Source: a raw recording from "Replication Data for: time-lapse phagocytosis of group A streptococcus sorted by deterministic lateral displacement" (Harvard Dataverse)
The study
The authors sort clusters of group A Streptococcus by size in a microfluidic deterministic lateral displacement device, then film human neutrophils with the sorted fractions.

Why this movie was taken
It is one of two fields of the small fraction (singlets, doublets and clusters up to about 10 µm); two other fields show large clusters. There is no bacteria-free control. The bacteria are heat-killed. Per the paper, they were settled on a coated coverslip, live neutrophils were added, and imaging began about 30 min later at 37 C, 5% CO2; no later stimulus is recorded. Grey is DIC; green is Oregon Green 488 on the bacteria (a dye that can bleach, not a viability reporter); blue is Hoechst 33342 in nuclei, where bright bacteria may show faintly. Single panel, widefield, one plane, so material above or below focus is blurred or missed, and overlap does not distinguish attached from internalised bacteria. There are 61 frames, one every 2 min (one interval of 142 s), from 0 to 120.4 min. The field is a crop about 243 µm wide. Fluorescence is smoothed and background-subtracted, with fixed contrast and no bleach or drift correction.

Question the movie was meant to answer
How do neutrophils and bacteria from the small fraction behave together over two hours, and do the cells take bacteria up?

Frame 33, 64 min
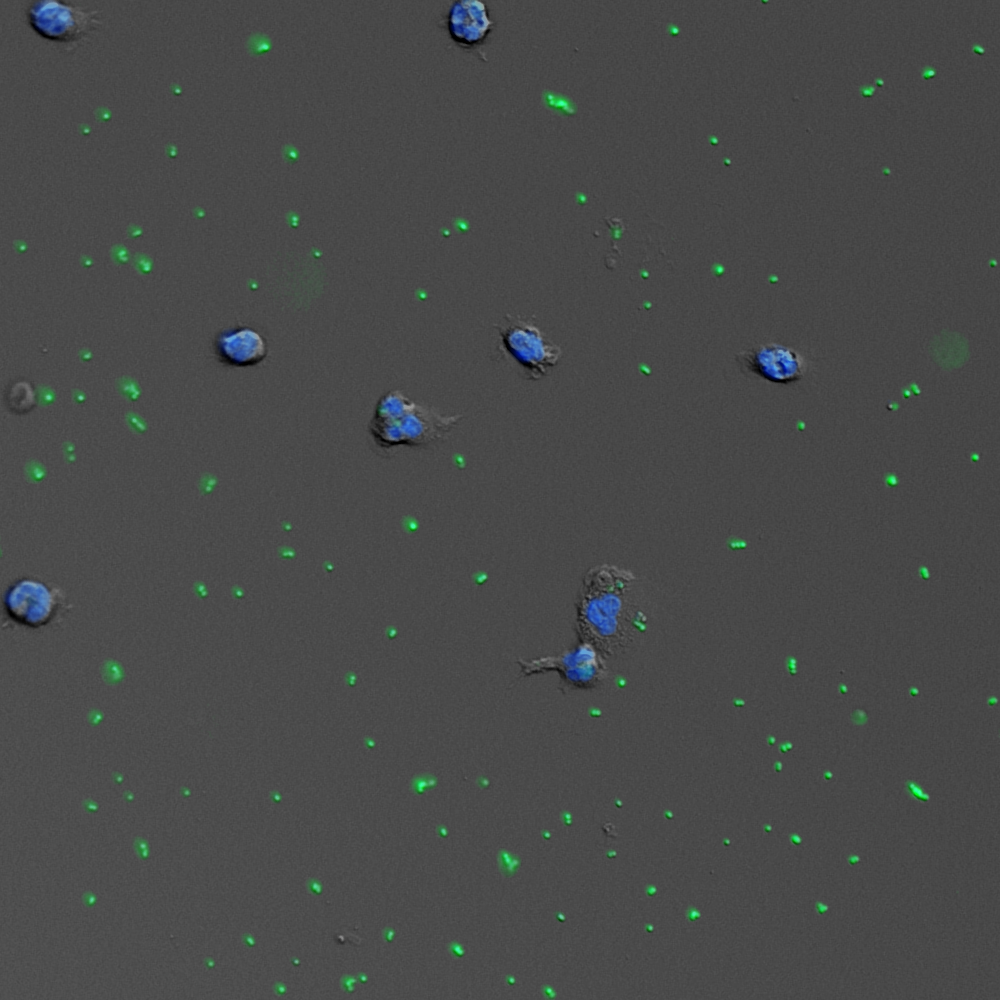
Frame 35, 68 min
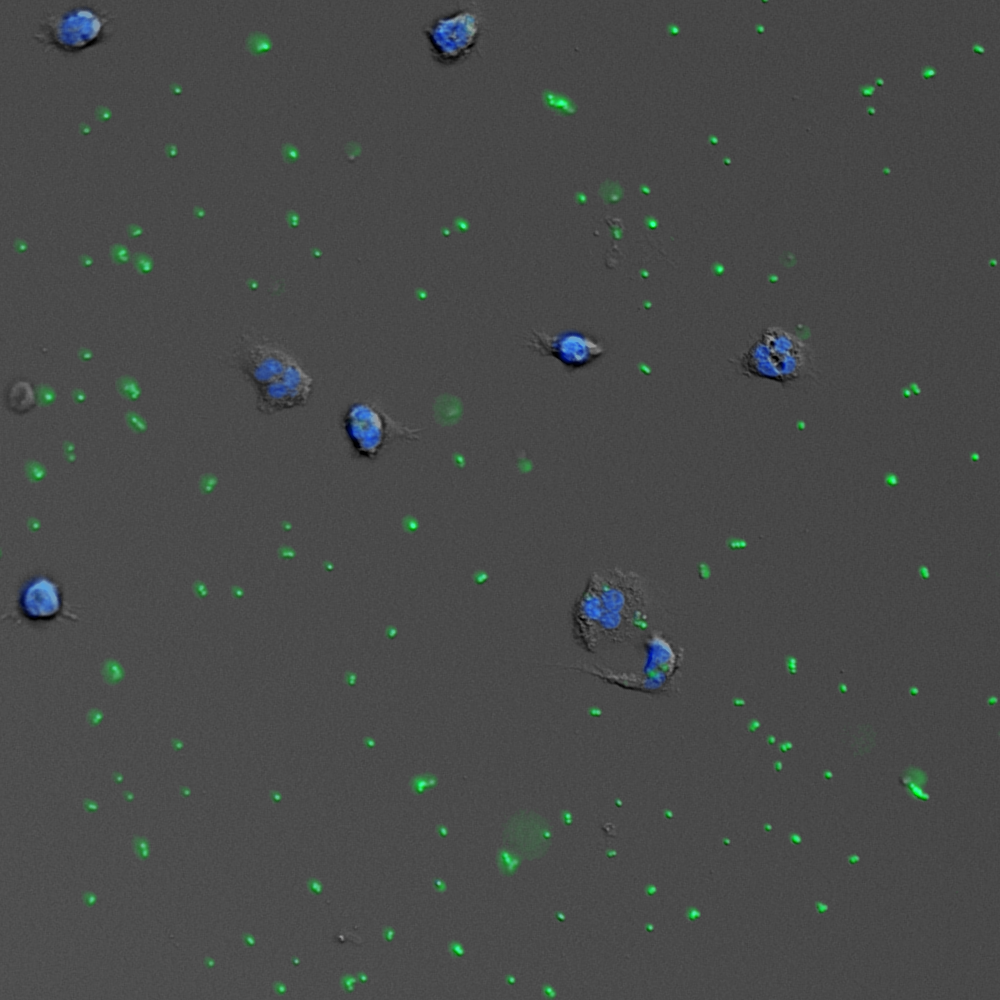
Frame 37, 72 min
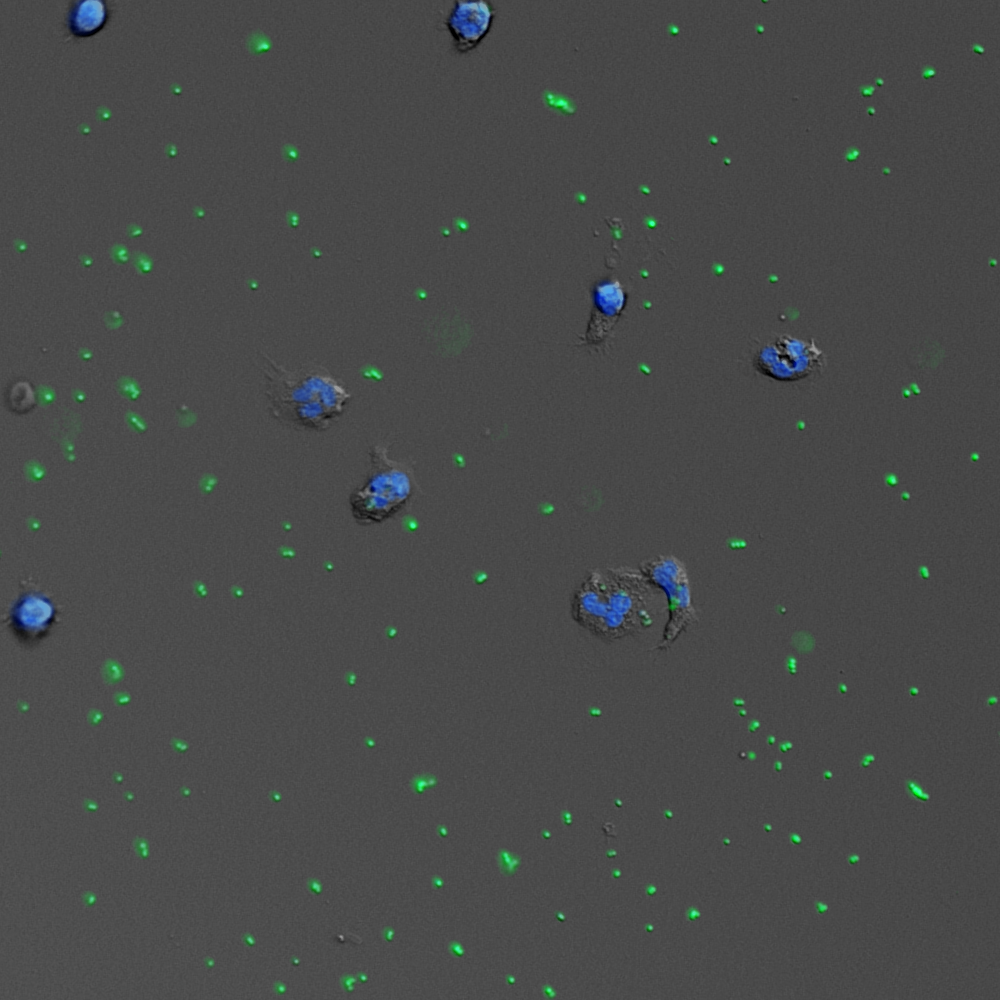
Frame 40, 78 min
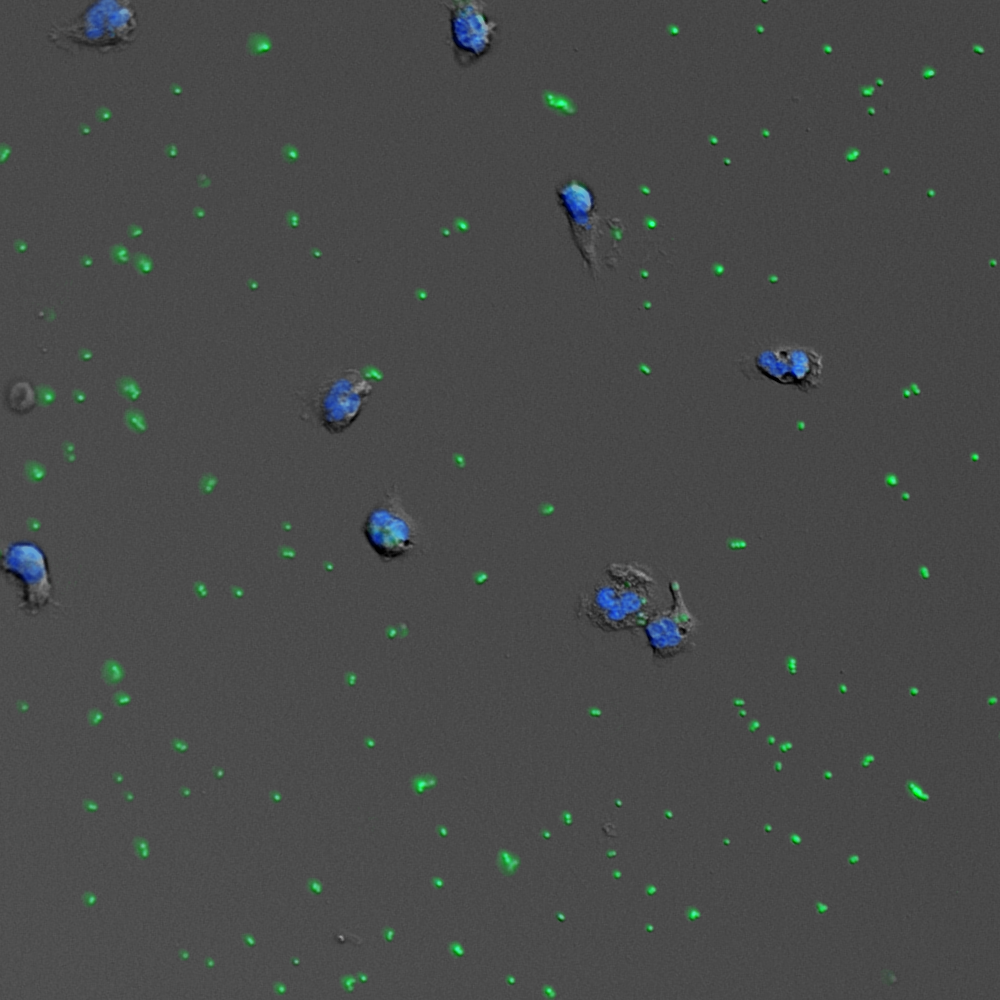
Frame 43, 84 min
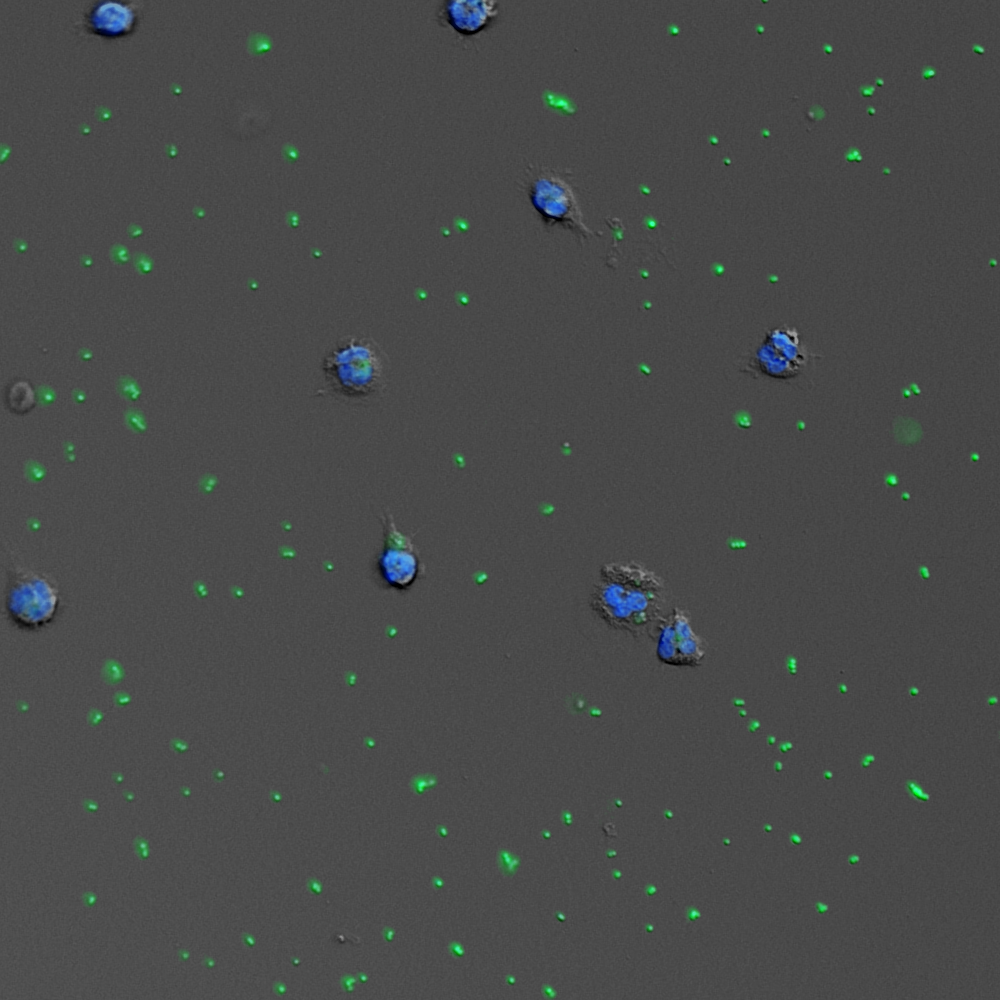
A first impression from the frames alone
One neutrophil takes bacterial cargo from the margin of another. Seen: the late-activated cell presses against a bright cluster at the large cell's margin. By the next frame most of that signal is gone, dim granules remain, and new bright spots sit on the side of the late-activated cell that had faced the cluster. At the same time its own signal rises by a similar amount. Inference: cargo already collected by one phagocyte was accessible and was taken by a second. It could be extruded phagosome content, bacteria never engulfed, or membrane-wrapped material (trogocytosis). Collection of targets is usually scored as one cell per target, so hand-over would distort per-cell uptake counts.

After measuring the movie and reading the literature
One neutrophil takes a bacterium another had collected
In one event, a crawling human neutrophil touches a clump of dead streptococci gathered at another neutrophil's rear edge and within two minutes apparently leaves with one bacterium from it; the film cannot tell whether that bacterium had ever been inside the first cell.

What could not be tested comes first: nothing here shows whether the transferred bacterium was ever inside the first cell, because there is one focal plane, no membrane or outside-only label and one frame every two minutes. This is also a single event.

A large, spread neutrophil carries a small clump of heat-killed streptococci at its rear edge. A second neutrophil, which has just swallowed a free coccus, crawls round and presses against the clump at 70 min (frame 36). Two minutes later it has moved off and the brightest member of the clump is gone.

The measurements support that description. With green separated from nuclear colour and the display gamma undone, the clump declined slightly before contact, then fell from 12.6 to 3.8 between frames 36 and 37. Fits show one bright component of 8.7 gone while intermediate and dim ones stayed; in DIC there are fewer bodies. The touching cell gained 7.5, with new bright spots on the side that had faced the clump. No rise that large occurred in 290 comparable intervals of isolated cells over two movies. The images are smoothed, background-subtracted and gamma-compressed, and single-plane capture can hide signal; these could distort amounts, but a reference doublet was steady and drift and repeated frames are excluded, and they would not remove one body beside sharp neighbours.

Several measurements count against over-reading. The recipient's signal twice fell by about 5 with no exchange, the gain depends on hand-drawn boxes, and an automatic mask that merged clump and recipient at contact shows no gain. A drifting particle seen nearby at frames 34-35 could not be traced at frame 36. Hand-over remains the best reading, about 80%.

The donor had collected such bacteria: two free cocci vanished into it at frames 20-22, bright cocci lay over its nuclear region, and by frame 26 bright cocci lay at its rear. That fits expulsion, but equally bacteria stuck to the surface and carried rearward. Ordinary uptake of an accessible bacterium suffices.

There is no confirmed repeat. A finder that recovers this event had only three qualifying spot-frames in the second small-fraction movie and no hand-over, so absence there says little; the large-cluster movies cannot be scored.

The nearest print report, Pazhakh and colleagues, describes neutrophil-to-neutrophil transfer of fungal spores by drop-off and re-uptake in zebrafish. What is left as new is only the human, streptococcal, in vitro setting. The source paper could not be read; the dataset record does not mention it.

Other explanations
1) Recipient's older cargo came back into focus while the donor's bacterium dimmed or left focus, about 8%. For: recipient swings of about 5 without exchange. Against: remaining donor bodies stay sharp, a DIC body goes, and a rise of 7 or more was seen in 0 of 290 isolated-cell intervals.
2) A drifting bacterium supplied the gain and the donor's was lost to the medium, about 10%. For: a mobile particle (signal 15-19) at (682,576) in f34 and (705,570) in f35 was not found at f36 in a contrast-stretched search; small new signals at the right edge at f37 may or may not be it. Against: its signal is about twice the gain, and a second simultaneous loss is needed.
3) Trogocytosis or withdrawal of an enclosed phagosome: about 15%, counted within the 80% for hand-over. For: bright cocci lay within the donor outline at f22-24. Against: they stood outside the dense body for 20 min; no membrane marker.
4) Bleaching, drift, clipping or a repeated frame, under 2%.
5) Two lobes of one cell, under 1%: separate nuclei and bodies before and after.

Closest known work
NEAREST: PMC6746390 (Pazhakh 2019, passages read): zebrafish; live neutrophils pass fungal spores to macrophages by tethered contact, and the caption of S5 Fig A / S7 Movie A describes neutrophil-to-neutrophil transfer by spore drop-off, donor departure and re-uptake. Same: a second neutrophil takes cargo a first had carried, and the same caution about assuming who first ate a target. Differs, and all that is left as new: heat-killed streptococci, human cells in vitro, donor still beside the clump.
PMC4786427 (Steele 2016, passages read): trogocytosis-associated transfer of Francisella, Salmonella and beads between macrophages. Same: contact transfer between phagocytes of one type. Differs: macrophages; intracellular cargo and membrane exchange shown.
PMC12043706 (merocytophagy, passages read): macrophages acquire bacteria and cytosol from live donors in contact. Differs: macrophages, no neutrophil pair.
PMC7480536 (not opened, abstract): dendritic cells expel phagocytosed bacteria. Differs: no second phagocyte.

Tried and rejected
Nuclei add about a third of their blue value to green, so raw green misleads; the result held for three unmixing values. Drift, repeated frames and reference fading rejected. Positive control: uptake of the free coccus at (622,683), 16.7 to 0.16 at f34-35, was detected with a recipient gain of only 7.5, so uptake can hide about half the signal and equality of loss and gain is not in itself expected. First contact finder missed the known event and over-called split nuclei, so its negatives do not count; the finder of a check recovers the event but had only 3 spot-frames in the replicate. Automatic nucleus masks of a check merge cluster and recipient at f36 and so cannot test the gain. Search for the drifting particle at f36 did not find it.

